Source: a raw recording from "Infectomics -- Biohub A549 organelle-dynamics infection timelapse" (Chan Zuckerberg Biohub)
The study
Live A549 human lung adenocarcinoma cells carrying a fluorescent organelle reporter are imaged in 3D over time on a combined label-free and light-sheet microscope, uninfected or infected with Zika or dengue virus. With this marker, uninfected and dengue fields (12 each) are listed.

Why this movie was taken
It is one field of many in a collection pairing organelle and label-free images across conditions; it was not chosen for what it shows. Well B2 received dengue virus at MOI 5. Top panel: TOMM20 (mitochondria, green). The archive lists a viral sensor (magenta), but this well shows only background there, so no channel reports which cells are infected. Bottom panel: label-free phase, same field, one plane. There are 33 frames, 28.3 min apart, from 3.5 to 18.58 h after infection (taking the archive's 'hours post perturbation' as the first frame); 0.178 µm per pixel. Fluorescence is a projection that may not span the cells' whole depth, shown at gamma 0.7 with fixed contrast; the brightest parts can saturate. Bleaching, drift and focus are uncorrected. Fields of one well may overlap.

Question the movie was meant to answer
Do the distribution, shape or brightness of mitochondria, and the cells' appearance in phase, change over these hours after dengue virus was added, and if so, how and when?

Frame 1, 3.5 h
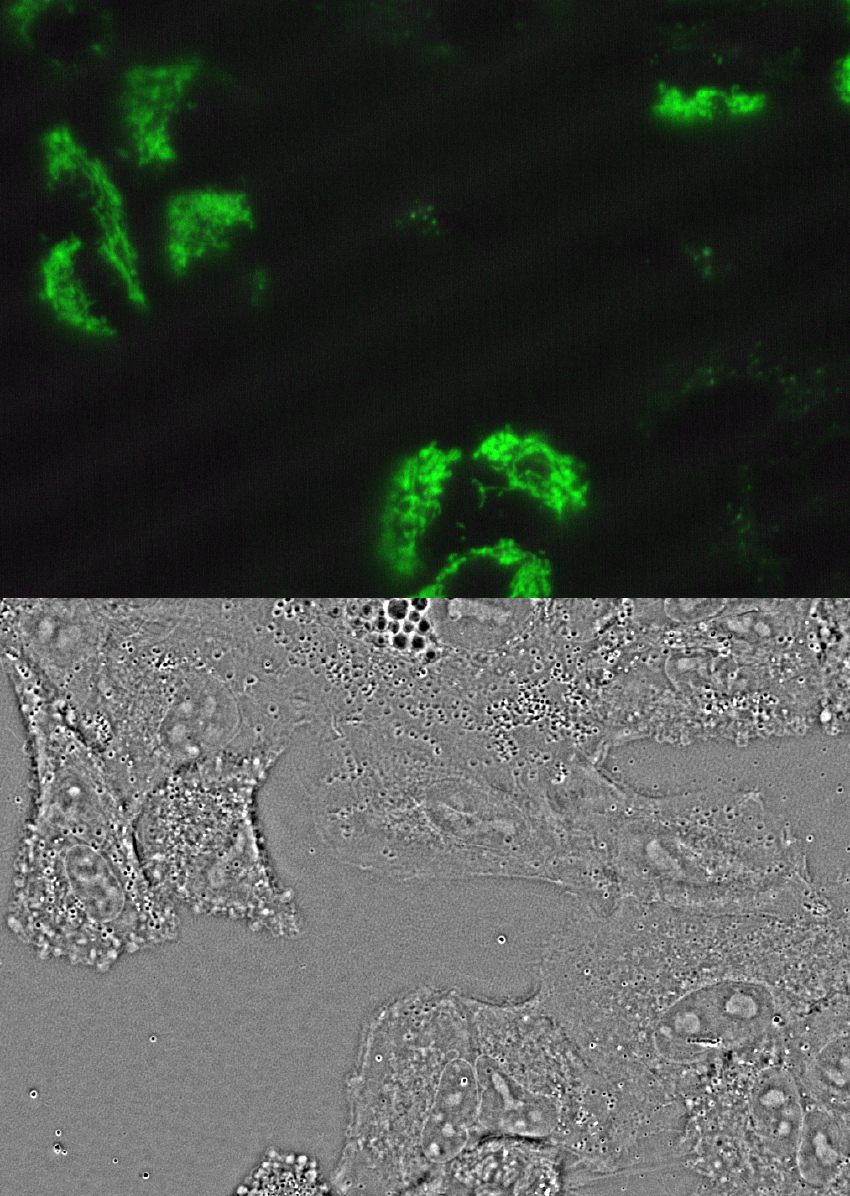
These are A549 lung adenocarcinoma cells in a loose sheet beside bare substrate, and the reporter marks TOMM20, the outer-membrane receptor that helps bring nuclear-encoded proteins into mitochondria. Mitochondria normally move along microtubules and continually fuse and divide, so the shape of the network reflects the balance of these processes and the stress on the cell. Dengue virus replicates on ER membranes, which touch mitochondria. In other work it has been reported both to elongate mitochondria by restraining DRP1-driven fission and to cleave mitofusins, so either elongation or fragmentation would be plausible here.

At 3.5 h, entry and early translation are probably under way in any infected cells, with little new virus expected. The brightly labelled cells still hold dense, interconnected tubules packed beside or curved around the nucleus, including a thin strand reaching away from one mass, so there is no widespread fragmentation. Several large, flat cells show only faint puncta although phase shows them spread and intact, with clear nuclei and nucleoli; they probably express little reporter rather than lack mitochondria, and the puncta could be autofluorescent lysosomes. Dense round granules, probably lipid droplets or other vesicles, fill some cells. With no working infection sensor, this is a starting point, not an uninfected baseline.

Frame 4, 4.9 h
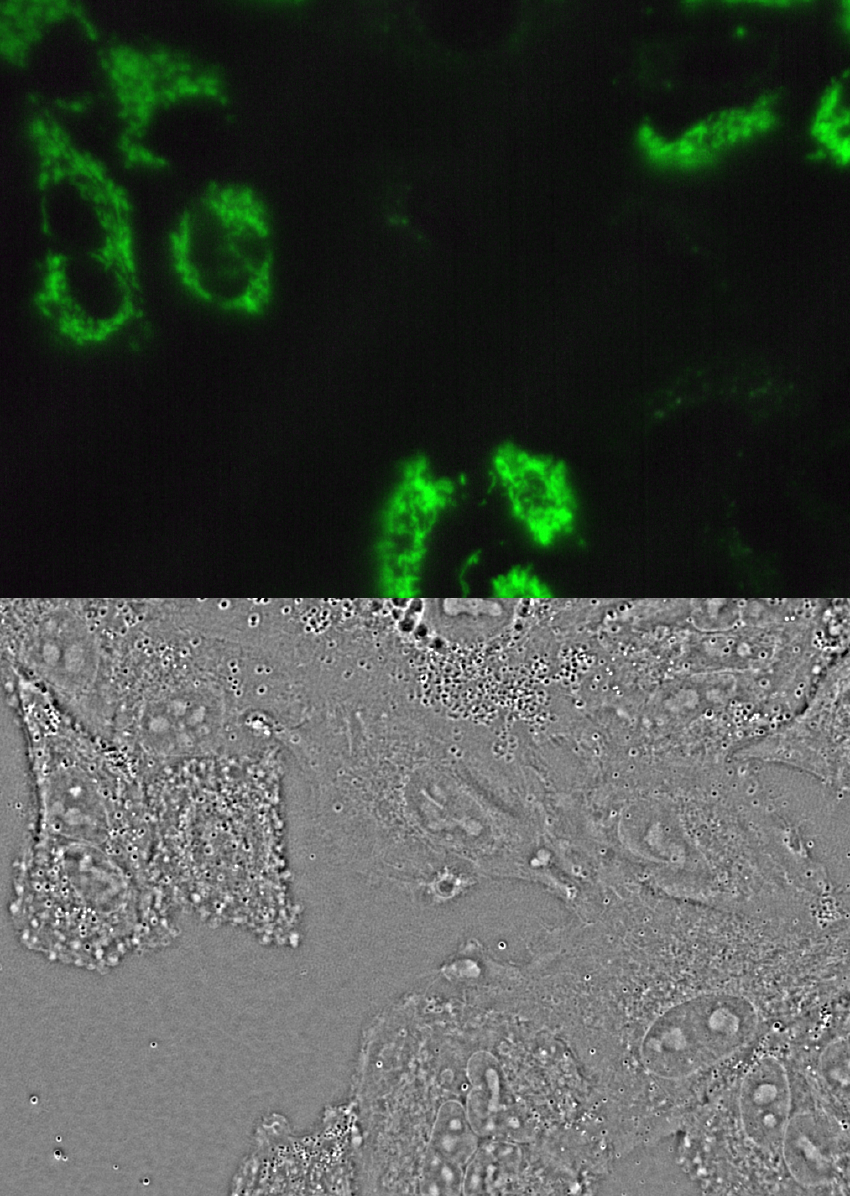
The cells are mainly migrating and moving their nuclei, and mitochondria rearrange around them with no sustained shift toward fragmentation. In the granular cell at the edge of the left-hand group, the nucleus lies in the free-edge corner at 3.5–4.0 h and moves into the cell body by 4.9 h. Its TOMM20-labelled mitochondria start as a cap on the body side of the nucleus, extend around it by 4.4 h and nearly encircle it by 4.9 h. A nucleus pushing into the mitochondrial mass explains this best, although transport along microtubules could add to it. Neither is specific to dengue.

In the lower cluster, one mass becomes more compact, and thin looped strands at its border at 4.4 h appear as short pieces at 4.9 h. Fission is possible, but strands leaving the imaged depth would look the same, and slightly softer focus blurs tubules elsewhere. The cluster's bottom cell thickens into a steep, rounded rim at 4.0 h and is flat again by 4.4 h, a contraction too brief to look like a completed division, though most of the cell is out of view.

Phase shows a cell edge creeping into the upper gap and the bottom-edge cell extending toward its neighbours. Nuclei stay intact, so there is no clear cytopathic effect yet.

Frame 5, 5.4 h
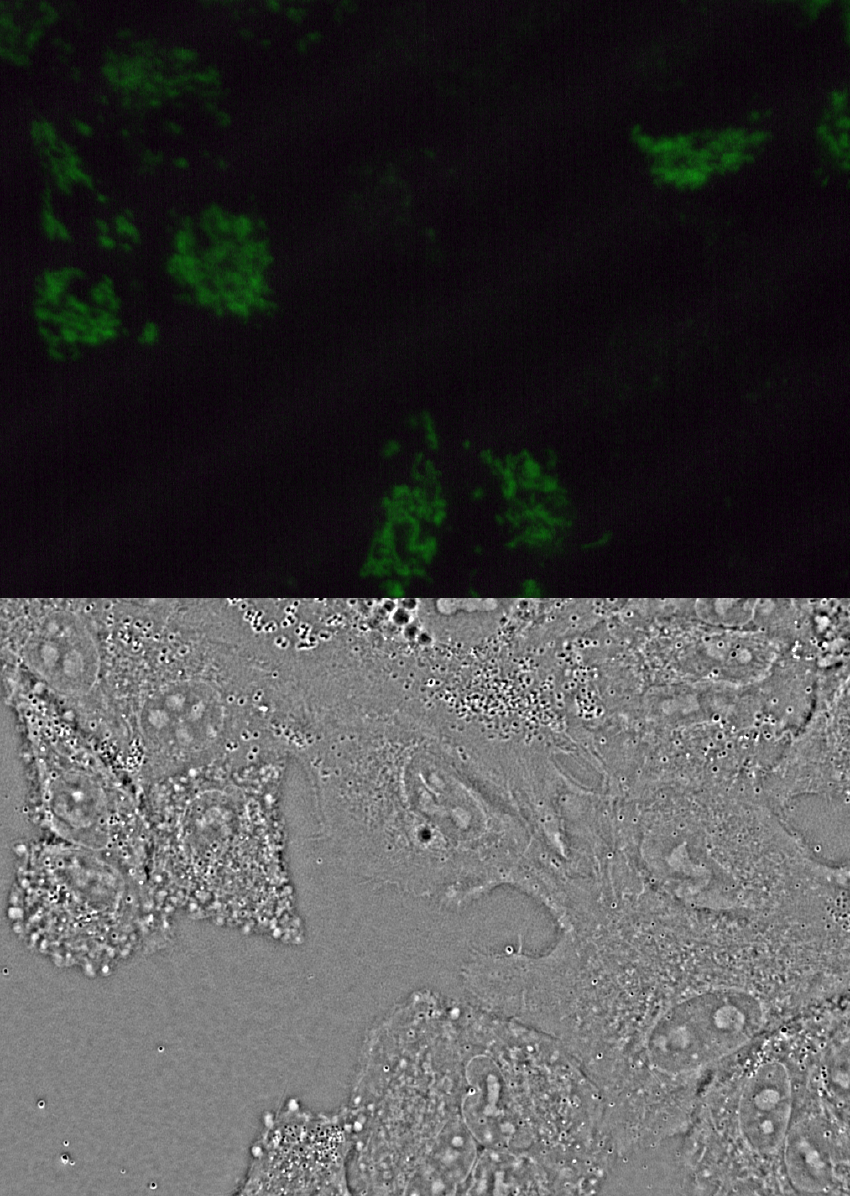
The cells keep migrating and closing the sheet, while the sudden TOMM20 dimming is best explained by how this frame was recorded rather than by mitochondrial damage. Every bright cell dims together, and the signal over bare substrate falls too, in this channel only, as expected if less light or fewer planes were collected; losing TOMM20 by mitophagy in every cell within 28 minutes is unlikely. The shorter, more separated pieces may therefore be parts of tubules left out of the recording, and cannot be counted as fission. Curved, branching strands persist in the lower cluster, so at least part of the network remains tubular.

The granular cell's change of pattern is partly real. Its nucleus has now travelled roughly 11 µm from the free-edge corner to the opposite end of the cell, and the mitochondria that ringed it are left as a patch on its free-edge side, overlapping its lower part.

Phase shows the central flat cells spreading lamellae over bare substrate, narrowing the gap between them to a smooth, concave notch. This probably reflects actin-driven protrusion. Nuclei and nucleoli remain intact, with no rounding or detachment, so dengue cytopathology is still not evident.

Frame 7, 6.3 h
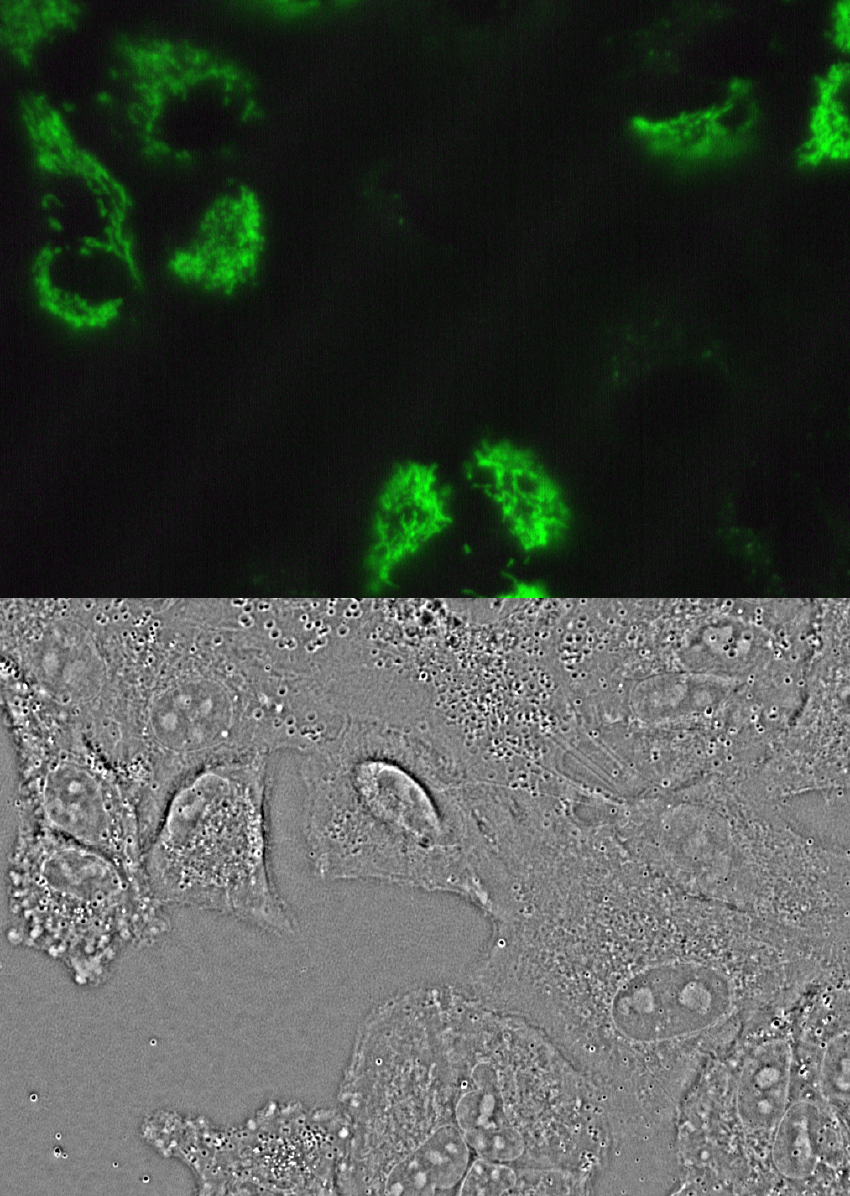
The TOMM20 signal returns in every bright cell by 5.9 h and persists at 6.3 h, so the dimming at 5.4 h was a fault of that one frame, not lost mitochondria. The networks are still tubular: dense meshwork fills the lower cluster, and the elongated left-hand cell draws its mitochondria into long, parallel strands, probably along microtubules. The granular cell again holds its mitochondria as a cap, but on the opposite side of the nucleus from 3.5 h, because the nucleus has moved roughly 14 µm past them, away from the free-edge corner. This argues against widespread fragmentation, but does not show virus-driven elongation.

Phase shows more change in cell shape. The notch closes as its neighbouring cells meet, and the bottom-edge cell extends over bare substrate. The central flat cell's nucleus gains a strong rim by 5.9 h, and the granular cell's nuclear region follows at 6.3 h as its body narrows and a smooth lamella trails from it. Because other nuclei do not change alike, these two cells have probably thickened locally through contraction. Early mitotic rounding or stress is possible, but neither cell detaches and infection is unknown.

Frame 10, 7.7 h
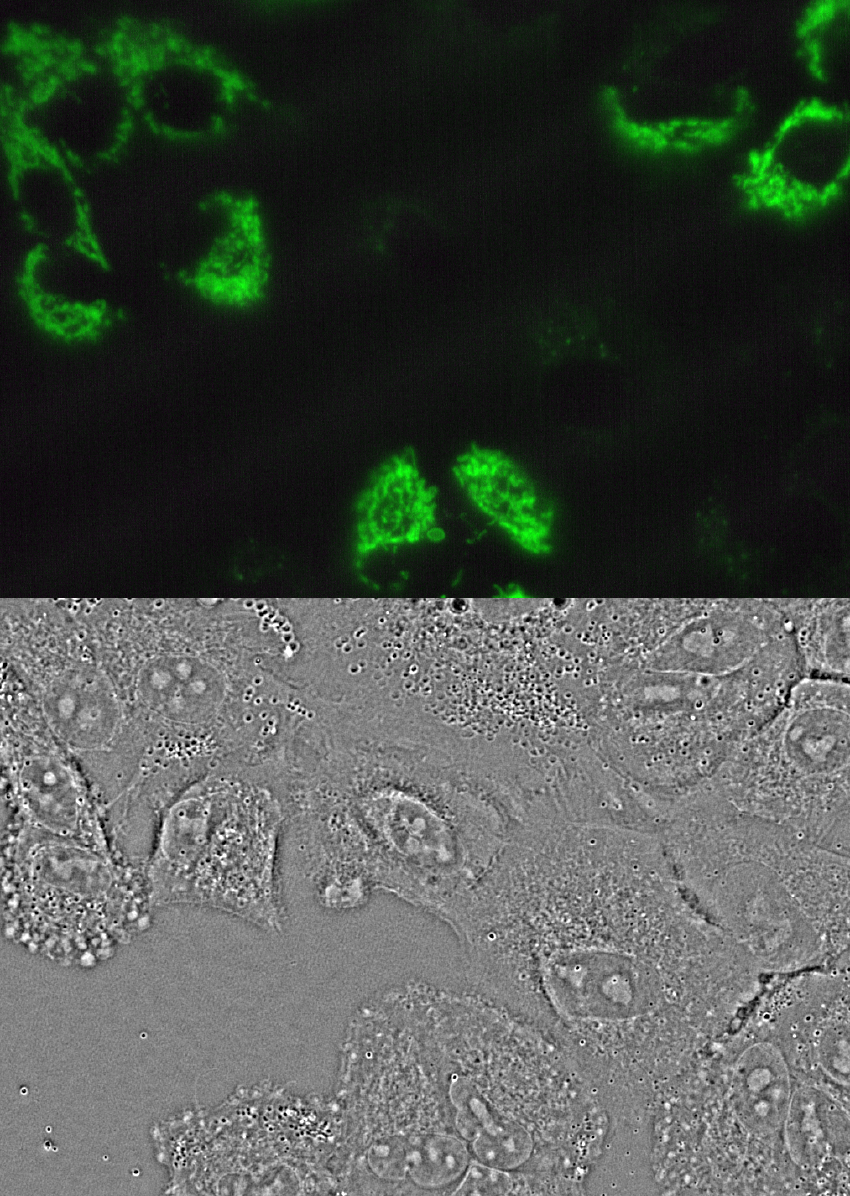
The cells are still migrating and remodelling their contacts, while TOMM20 shows a largely tubular mitochondrial network with no field-wide fragmentation. A bright cell moves in at the right-hand edge, and its mitochondria stand out as a nearly complete ring around the nucleus. The granular cell's cap again curves around one side of its nucleus, and dense meshwork persists in the lower cluster.

One local change stands out: a hollow, round TOMM20 profile, roughly 2–3 µm across, sits at the edge of the lower cluster's left mass at 7.3 h and stands clear of it at 7.7 h. It could be a swollen mitochondrion, a tubule curled into a ring or mitochondrial membrane around a vesicle. Swelling and curling are known in stressed cells, but one example is not a dengue effect.

In phase, the central cell's strong nuclear rim softens and its nucleoli become clear again, so early mitosis now looks unlikely; it probably thickened temporarily and respread. The flat cell beside it shows a similar, briefer nuclear rim at 6.8 h. A small ruffle or bleb forms at the central cell's free edge. The large flat cell's nucleus travels roughly 11 µm toward the gap and becomes more angular, while dark seams form where right-hand cells meet, probably from ruffling or overlap. None detaches.

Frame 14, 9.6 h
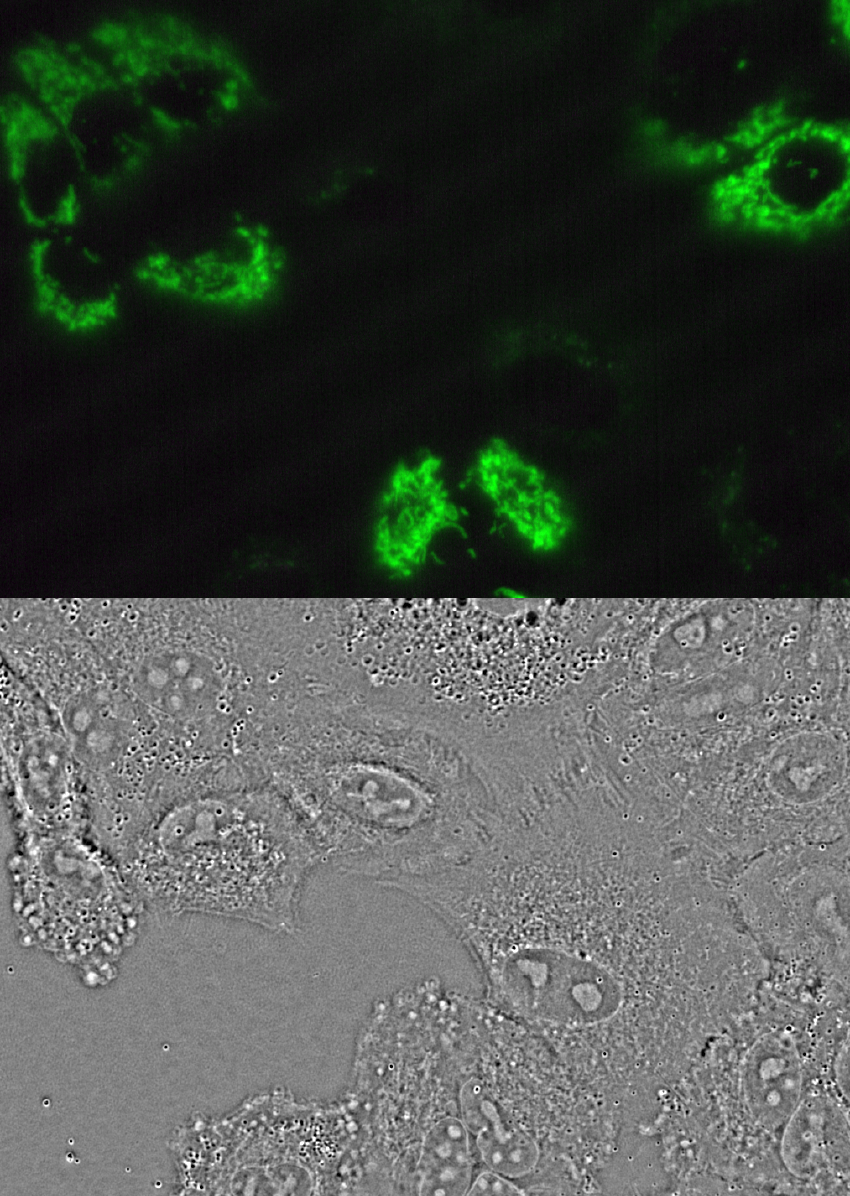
The cells are still in a migratory cycle, spreading, joining and shifting their nuclei, and their mitochondria follow without breaking up. After allowing for stage drift, judged from debris on the bare substrate, the large flat cell's nucleus moves about 10 µm further toward the gap and rounds from angular to a smooth oval, as if lateral tension has eased. The central cell has withdrawn its ruffle by 8.2 h and shifts toward the granular cell, which respreads to meet it. The dark seams between right-hand cells weaken but do not vanish: the lowest is still distinct at 9.2 h and broken by 9.6 h, so these contacts last longer than a passing ruffle and may be overlap.

The granular cell's mitochondria swing from beside its nucleus to a crescent on its free-edge side, probably by microtubule transport or nuclear rotation.

The hollow TOMM20 profile meets the lower mass at 8.2 h, where phase shows a smooth round body of the same size in the same place. It cannot be picked out at 8.7 h, when a pointed strand extends there, but a similar profile with its own phase outline lies at the same margin at 9.6 h. A round body, such as a swollen mitochondrion or a vesicle wrapped by mitochondria, is therefore more likely than a curled tubule. Tubules persist elsewhere and no cell detaches, so a dengue effect is still not evident.

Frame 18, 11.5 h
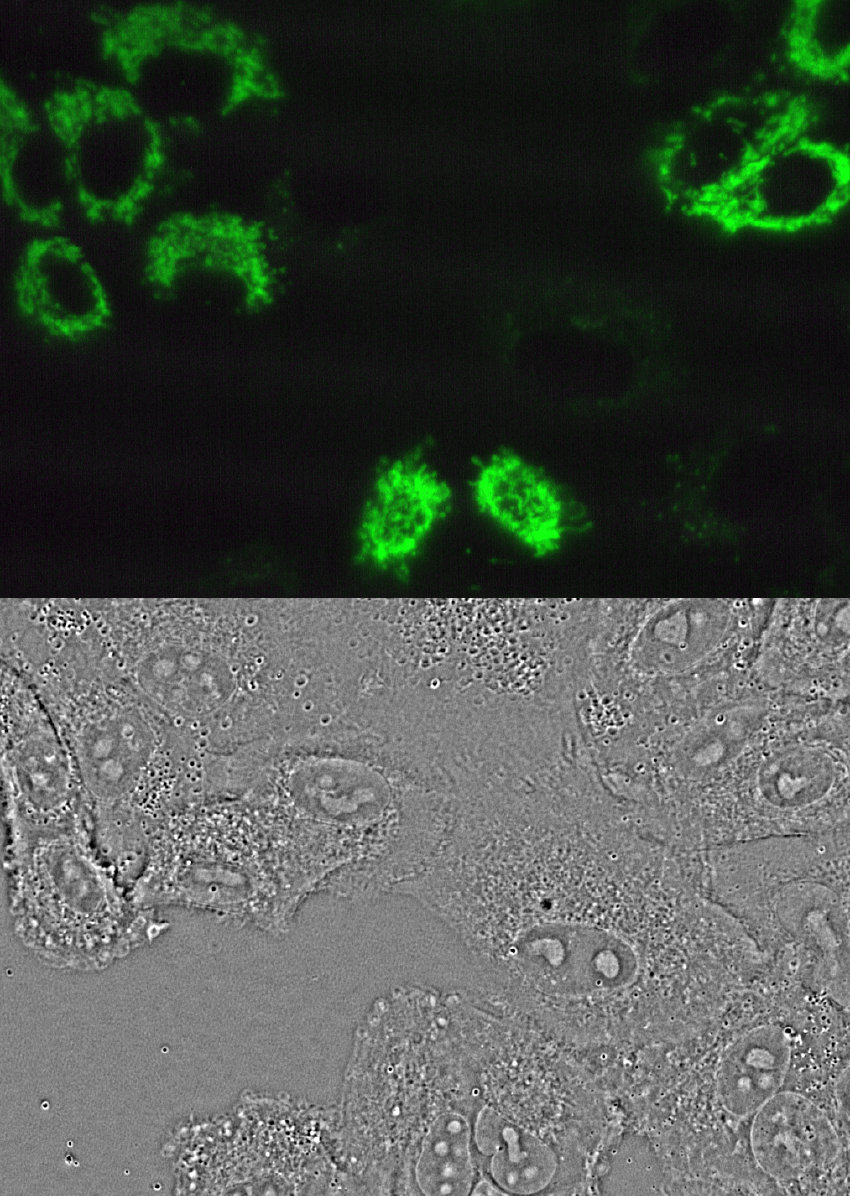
The granular cell moves its nucleus past its mitochondria, while the TOMM20 network stays largely tubular and no cell rounds up or detaches. Its nucleus travels roughly 9 µm toward the free edge and narrows. The mitochondrial mass stays near its old place, passing from a free-edge crescent through a ring (10.6 h) and a patch (11.0 h) to an arch behind the nucleus. This reverses the journey its nucleus made before 6.3 h. Nuclear translocation, probably driven by actin and microtubule forces, explains it better than transport of mitochondria.

The central cell thickens again, its nuclear rim sharpest at 10.1 h and softer by 11.5 h, as it slides against the granular cell. This fits repeated contraction and respreading.

Several upper cells now show clearer mitochondrial rings. Short rods crossing one nuclear region on the right could be fragments, but mitochondria above or below the nucleus entering the imaged depth are likelier. In the lower cluster, a round TOMM20 profile remains at the left mass's inner margin until 10.6 h, while open loops of thin strand appear beside the right mass at 11.0–11.5 h. Curled tubules and a round, possibly swollen body may therefore both be present. A dengue effect is still not evident.

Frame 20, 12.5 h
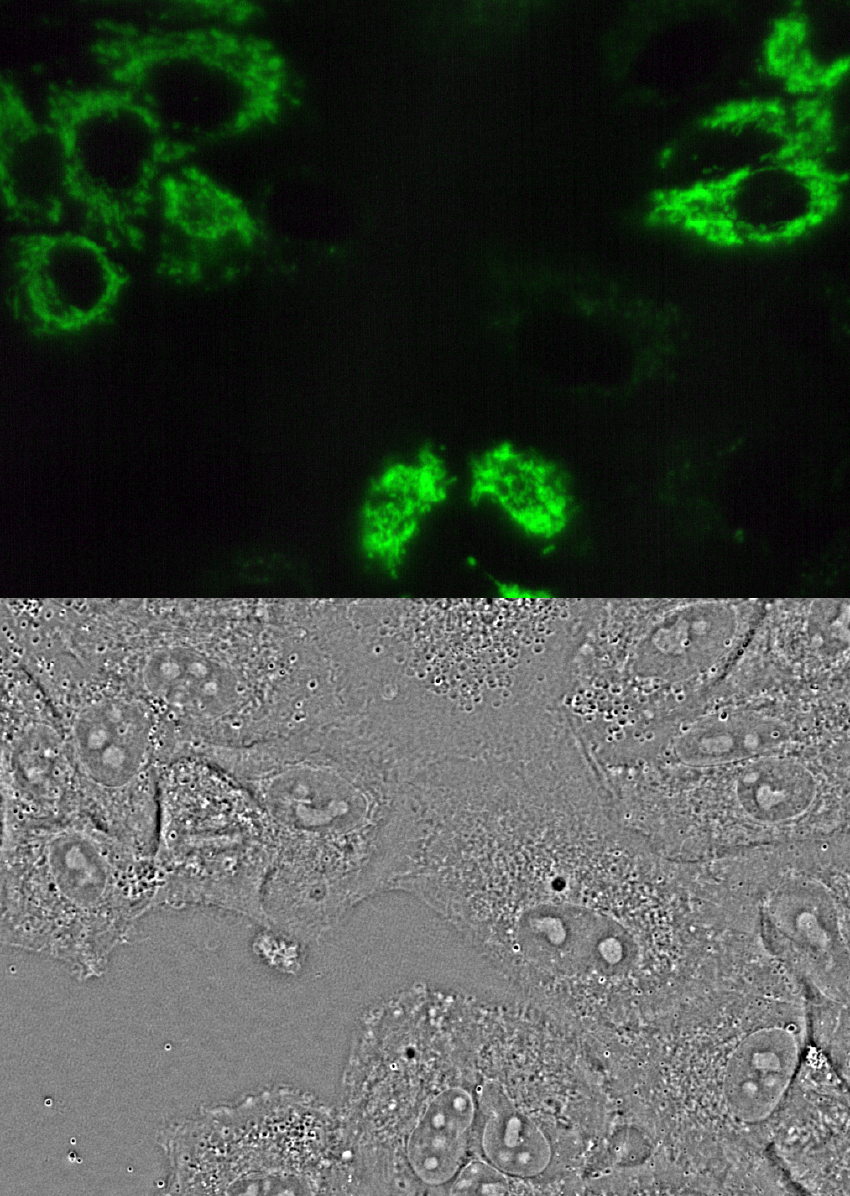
The left-hand cells are trading space: the edge cell relaxes and spreads while the granular cell shortens into a thicker block. The edge cell loses its thick border, and its mitochondria open into a wider ring. The granular cell gains a sharp upper border at 12.0 h and narrows between dark seams by 12.5 h, while its mitochondria go from an arch to a patch with a dimmer mass below. Contraction or crowding is likely; mitosis or early stress remains possible. A granular clump now sits just off the free edge, either shed material or drifting debris.

At the lower right, a cell with little reporter develops dark, steep borders by 12.5 h and its nucleus is no longer clear, suggesting abrupt thickening. This could precede rounding, but infection cannot be inferred. A dark round body beside the large flat cell's nucleus, first evident at 11.0 h, is larger by 12.5 h, when another appears in the lower cluster; these may be large lipid droplets or vesicles.

TOMM20 still shows tubular meshwork, with masses cupping the lower cluster's nuclei. The short rods over the right-hand nucleus largely disappear by 12.0 h, supporting an imaging-depth effect over fragmentation.

